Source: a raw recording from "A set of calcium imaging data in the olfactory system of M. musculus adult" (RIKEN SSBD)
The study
The authors use in vivo two-photon GCaMP imaging at several levels of the adult mouse olfactory system, and compare activity during nasal airflow (natural breathing, artificial sniffing or continuous flow) and during odors at several dilutions.

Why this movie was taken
It is one recording of many, a blank (no odor, inferred from the file name) in a concentration series with mixtures containing guaiacol or acetophenone. The mouse is tracheotomized and artificially sniffed, one cycle per 0.6 s (inferred). GCaMP3 reports calcium in mitral/tufted cells of the olfactory bulb (dendrites in glomeruli, inferred). Both panels show the same 509 x 24 µm strip, 0.66 µm per pixel, enlarged 3x. Top: fluorescence in gray, fixed contrast, lightly smoothed. Bottom: dF/F against the mean of 48-53 s, 4 µm blur: black no change, red +30%, yellow +80%, white +150% or more, blue -25%, cyan -50%. There are 207 frames, 0.106 s apart, each the mean of 3 scans, from 48.0 to 69.8 s of a 73 s recording. Stimulus times are not recorded; odor onset in odor trials is inferred at about 55 s. No sniff trace, no motion or bleaching correction; detector offset not subtracted.

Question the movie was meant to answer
Without odor, does fluorescence along the strip change over time, and if so where, when and in which direction?

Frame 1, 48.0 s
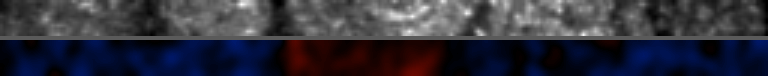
Mitral and tufted cells, the output neurons of the olfactory bulb, carry the GCaMP3 here, and the strip probably crosses several glomeruli where they spread their dendritic tufts. In the mouse bulb, each glomerulus collects axons from sensory neurons expressing one odorant receptor. Those axons release glutamate onto the tufts, while periglomerular and short-axon cells adjust and inhibit the response. Many olfactory sensory neurons also respond to the pressure of airflow, and airflow alone drives sensory axons in about half of glomeruli [PMC13116878], so artificial sniffing can drive some without odor. This blank tests how much the output neurons' calcium varies on its own or with airflow, the background against which a weak odor response must be judged.

The tufts appear as mottled, moderately fluorescent territories about 60–120 µm wide, separated by narrow dark gaps, probably glomerular borders. The central territory is slightly above its own 48–53 s average, by about 5% and locally 10%, while tissue on both sides is about 2–6% below. The elevation starts at one dark gap but fades some 25 µm before the other, so it only partly respects the borders. Tufts sharing one input could be active together, but so small a difference in one frame could also be noise or focus. Because this frame lies inside the reference period, the territory must also spend time below this level. Whether it follows the sniff cycle or slower input cannot be told yet.

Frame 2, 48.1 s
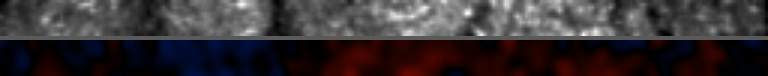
Calcium in the mitral and tufted tufts is now slightly raised over a much wider stretch. Within about 0.1 s, the territory on the far side of the central one went from about 2% below its average to 3% above, and the tissue beyond it rose from about 5% below to near average. The central territory stays about 5% up, while the neighbour on the other side is still about 3% below, so the strip is not uniform at this moment. One possibility is that glomeruli are driven at different phases of the same artificial sniff, as receptor types differ in airflow sensitivity and latency.

The elevation now crosses a dark gap, and the near edge of the central territory has returned to average, so its outline is not that of one glomerulus. GCaMP3 usually decays over hundreds of milliseconds, so that fast local drop is probably partly noise or slight tissue movement, including focus. Only a repeat at about 0.6 s would tie these small changes to airflow.

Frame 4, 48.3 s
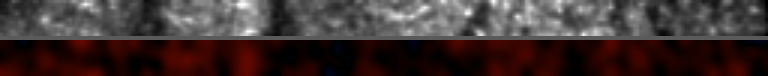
Calcium in the tufts has risen across the strip in a staggered order over about 0.2 s. The territory beyond the central one, its outer neighbours and the tissue outside the lagging territory all reached their highest level midway, at about 6–11% above average, and are already falling. The lagging territory rose later, from about 3% below its average to about 7% above, and is still climbing, while the central one has slipped from about 5% to 2% above. The lagging territory rose over two successive 0.1 s steps, so this is less likely to be single-frame noise. Such an order would fit glomeruli driven at different phases of one artificial sniff, but only about half an inferred cycle has passed.

Nearly all the tissue was slightly raised together midway through this interval. Shared airflow drive could do that, but so could pulsation shifting the focal plane. The tufts keep their shape and place, so any movement is small or along the optical axis.

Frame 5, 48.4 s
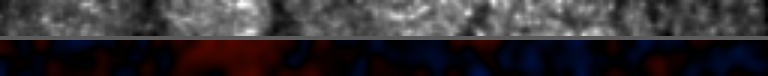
The tufts in the previously lagging territory now hold raised calcium largely on their own. They are still about 6% above their average, just past their own peak, while the territory beyond the central one has dropped within 0.1 s from about 5% above to 2% below and the rest of the strip is near average. The elevation covers roughly 70 µm and ends close to the dark gaps on either side, as expected if the mitral and tufted dendrites of one glomerulus share a sensory input. This supports the idea that those gaps are glomerular borders.

The lagging territory is therefore about one 0.1 s step behind its neighbours in rising and falling. A later receptor drive in that glomerulus would produce this; a single shared focus shift would not by itself. The drop elsewhere is quick for GCaMP3, whose signal took roughly 0.2 s to decay in beating heart muscle cells [PMC4630588], so noise or a brief focus shift may add to it. The strip has not yet been followed through a full inferred sniff, so sniff locking remains untested.

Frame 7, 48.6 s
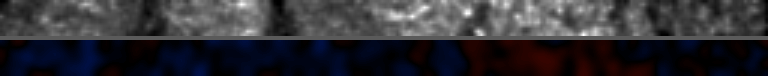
The output-neuron tufts now begin what looks like a second cycle. The territory that lagged, then rose, fell from about 6% above its average to about 3% below within 0.1 s and stays low, as the whole strip dipped together by a few percent. The territory about 80 µm wide beyond the central one then turned first, rising in one step from about 4% below average to 3% above, starting at the dark gap.

That rise nearly repeats the one this territory made just after 48.0 s, again ahead of the lagging territory, and the interval is about 0.5–0.6 s, close to the inferred sniff. It is the first sign that the tufts may follow airflow, with timing that differs between glomeruli, though one repeat cannot establish it. The central territory, raised at the start, is slightly below average and does not repeat its earlier elevation, so that may have had another, slower cause. The shared dip is quick for GCaMP3, so pulsation or a small focus shift may contribute.

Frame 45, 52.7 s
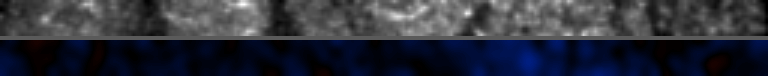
The output-neuron tufts cycle regularly over these four seconds, with a rise and fall about every 0.60 s in all the territories except the central one, where the rhythm is weak. Each cycle swings about 9–15 percentage points between trough and peak. The territory beyond the central one leads, its outer neighbours follow within about 0.03 s, and the lagging territory comes about 0.07–0.08 s later. In the last cycle much of the strip dipped, rose about 4–7% above average, then dipped again, so this frame lies on a falling phase.

A stable period equal to the inferred sniff, with a fixed order between glomeruli, is what airflow-driven receptor input with glomerulus-specific latency would give. Pulsation from breathing through the tracheal tube could share part of the rhythm, but would not easily stagger it.

Slower changes also occur. From about 50.0 to 50.7 s the central territory rose to about 6% above average while the territory beyond it sank to its lowest cycles, then both recovered. Slow spontaneous input or inhibition between glomeruli could do this. The glomerular pattern and overall brightness are otherwise steady.

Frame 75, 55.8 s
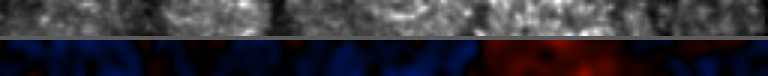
The output-neuron tufts in the territory beyond the central one now go through stronger calcium cycles. Its peaks, about 5–9% above average around 53 s, reached about 13% at 54.1 and 54.8 s, then 21% at 55.4 s. In that last cycle calcium climbed from about 4% below average within roughly 0.3 s, fell back to average over the next 0.3 s, and is rising again about 0.6 s after the cycle began. The trough also lies near average rather than below it, so the mean level has risen as well as the peaks. The lagging territory again rose later and less, to about 7%, while the central one barely moved.

The recurring order at the inferred sniff period fits airflow-locked drive with glomerulus-specific timing and gain. The sharp edge at the dark gap argues against a uniform focus shift, though pulsation could still contribute.

The strongest cycle comes near the inferred odor time, but the build-up started about a second earlier, with the part of the territory farthest from the central one leading. Spontaneous variation in excitability could explain that start; a pressure change from valve switching or trace odor in the line could explain only the later step.

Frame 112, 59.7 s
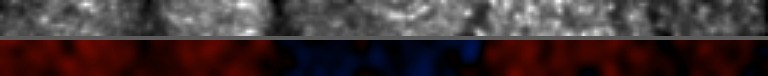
The output-neuron tufts keep their calcium rhythm at the inferred sniff period, but now ride on a raised level in more glomeruli. The lagging territory jumped at 56.0 s to about 17% above average for two cycles, then settled to peaks of 10–13%. Its outer neighbour joined gradually, reaching about 11% from 57.9 s, while the territory beyond the central one peaks mostly between 9 and 20%. That territory again rises first, by less than 0.1 s, and the central one stays flat at about 2% below average.

Troughs in these glomeruli return only to average or slightly below, where earlier they fell about 5–7% below. Averaged over a cycle, calcium is therefore about 4–8% higher, while the swing itself has grown little in the lagging glomerulus and by about a third in the leading one. Stronger tonic drive or reduced inhibition would fit, as would larger airflow per sniff in glomeruli sensitive to it. The flat central glomerulus, with sharp edges on both sides, argues against a shared focus shift. The recruitment follows the inferred odor time, so a flow change at the valve or trace odor remains possible, as does slow drift in excitability.

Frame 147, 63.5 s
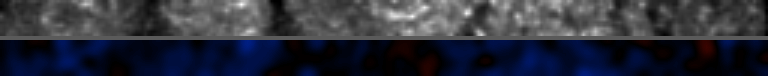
The output-neuron tufts still cycle near the inferred sniff period, but the raised level has ended. It lasted through about 61.5 s, with peaks near 20% in the territory beyond the central one and 16% in the lagging one at about 60.3 s, and 11–13% in the outer neighbour. Within the next two cycles all three fell. The lagging territory changed most: it now swings from about 10% below its average to only just above it. Its outer neighbour peaks near 3–6% and the territory beyond the central one near 9%. That territory still rises first and the lagging one about 0.1 s later, so the timing survives while the level falls.

The downward shift in the lagging glomerulus is larger than in its neighbours, which return to about their starting levels, so bleaching alone would not predict it. Weaker receptor input through adaptation, or inhibition by periglomerular and short-axon cells, could lower its tuft calcium; local focus drift could too. The raised period was therefore transient, as a passing flow change, trace odor or spontaneous variation would produce.

The central territory shows only a small rise of about 4% at 63.3 s.

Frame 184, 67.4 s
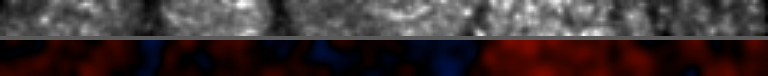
The output-neuron tufts have settled back into a rhythm of about their starting size at the inferred sniff period, with no return of the raised level seen around 60 s. The territory beyond the central one still leads, swinging from about 5–9% below its average to 4–10% above. The outer neighbour of the lagging territory follows by about 0.06 s and peaks near 5%, while the central one stays at or slightly below average. That stable order is what airflow-driven receptor input, differing in gain and latency between glomeruli, would produce.

The lagging territory keeps its rhythm and its delay but remains shifted down by about 4% on average, with troughs near 10–12% below and peaks barely above average. Its neighbours' cycle averages are near their starting levels, so the shift belongs to this glomerulus rather than to bleaching of the whole strip. Weaker tonic input or local inhibition would fit; a local focus change remains possible. Without odor, the tufts therefore fluctuate cycle by cycle, and slower level changes differ between glomeruli.

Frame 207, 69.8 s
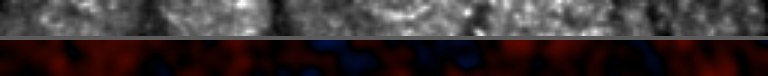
The output-neuron tufts end the recording still cycling near the inferred sniff period. In the last full cycle calcium fell over about 0.3 s from slightly above average in most territories to about 4–8% below outside the central one, then recovered. The territory beyond the central one again led, by roughly half a frame interval, with peaks of only 5–9%, so its lead in timing outlasted its lead in size.

The lagging glomerulus now dips deepest, to about 12% below average, and its cycle average sank further at about 68.5 s, from near 3% to 7–9% below, while its outer neighbour stayed near its usual level; it rises to about 3% above average only in the last frame. The central territory rose briefly by about 4% at 68.6 s and otherwise barely moves. A drop confined to one glomerulus fits weaker receptor drive or periglomerular inhibition, though local focus change could mimic it.

Overall, glomerulus-specific timing best fits airflow-driven input, perhaps with some pulsation added, but without a sniff trace this remains an inference. A weak odor response would have to exceed this fluctuating background, including the transient rise of about 4–8% in cycle average between roughly 55 and 61.5 s.

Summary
Mitral and tufted cells receive sensory input in glomeruli, where local interneurons adjust it. Many sensory neurons also respond to airflow, and output neurons can follow nasal airflow without odor [PMC3027679]. Here the tufts cycle every 0.60 s, the inferred sniff period, from start to end. Cycles swing about 9–15 percentage points in every territory except the central one. The territory beyond the central one leads; the lagging territory follows about 0.07 s later in every cycle. Slower changes ride on this rhythm. The leading territory's peaks grew from 54.1 s to about 21% at 55.4 s; the lagging territory jumped to 17% at 56.0 s; its outer neighbour joined by about 58 s. Their cycle averages stayed about 4–8% up until about 61.5 s. The lagging territory then dropped below its average and mostly stayed there, sinking again at about 68.5 s. The central territory was about 5% up at 48.0 s and again at 50.0–50.7 s, otherwise nearly flat.

Airflow-driven input is the likeliest source. In odor trials of the same series the same order is present before odor, and the rhythm can be silenced in one glomerulus while it continues in others. With the three weak mixtures the lagging territory falls 11–14% and loses about two thirds of its rhythm. Tissue pulsation would not stop selectively, so it can explain only a small part.

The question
Yes. Without odor, fluorescence rises and falls about every 0.6 s, in both directions. In the leading territory peaks average about 6% above and troughs 6% below before 54 s, about 16% above and 1% below from 55.2 to 61.6 s, then about 7% above and 5% below. The lagging territory and its outer neighbour also rise in that interval, to average peaks of 10–12%. After 62 s the lagging territory averages about 4–5% below its start, while the others return to near their starting levels, so bleaching of the whole strip is small. The central one changes little. The frames answer where, when and in which direction; cause stays partly open, because sniff trace, valve times and depth correction are missing. Sizes are territory averages with the detector offset left in, so true fractional changes are larger.

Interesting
1. The raised level coincides roughly with the odor period of other trials, yet begins in the leading territory about a second too early. Carry-over of the weak mixtures is unlikely: they raise the central territory first and most, by more than 80%, and lower the lagging one, whereas here the central one stays flat and the lagging one rises. A flow change at the valve, another contaminant or a spontaneous change in excitability remain. Confidence is high for the rise, low for its cause. Test with repeated blanks, logged valve and pressure signals, and trials without valve switching. Within it, the leading territory's cycle average varies between about 3 and 10%, so its uneven peaks are not only sampling.

2. The lag between glomeruli is shorter than one frame but recurs in every cycle and, at 0.05–0.10 s, in all four odor trials examined. Receptor-specific airflow sensitivity or local inhibition could set it. Confidence is high for the order, low for the mechanism. Test with faster scanning, changed sniff rates, and a pause in airflow while heartbeat and breathing continue.

3. The central territory hardly follows the sniff yet is the strongest odor responder in the other trials, so its tufts are healthy and in focus. Its receptor may be insensitive to airflow, or inhibition may cancel the drive. Confidence is moderate. Test by imaging its sensory axons and by local block of inhibition.

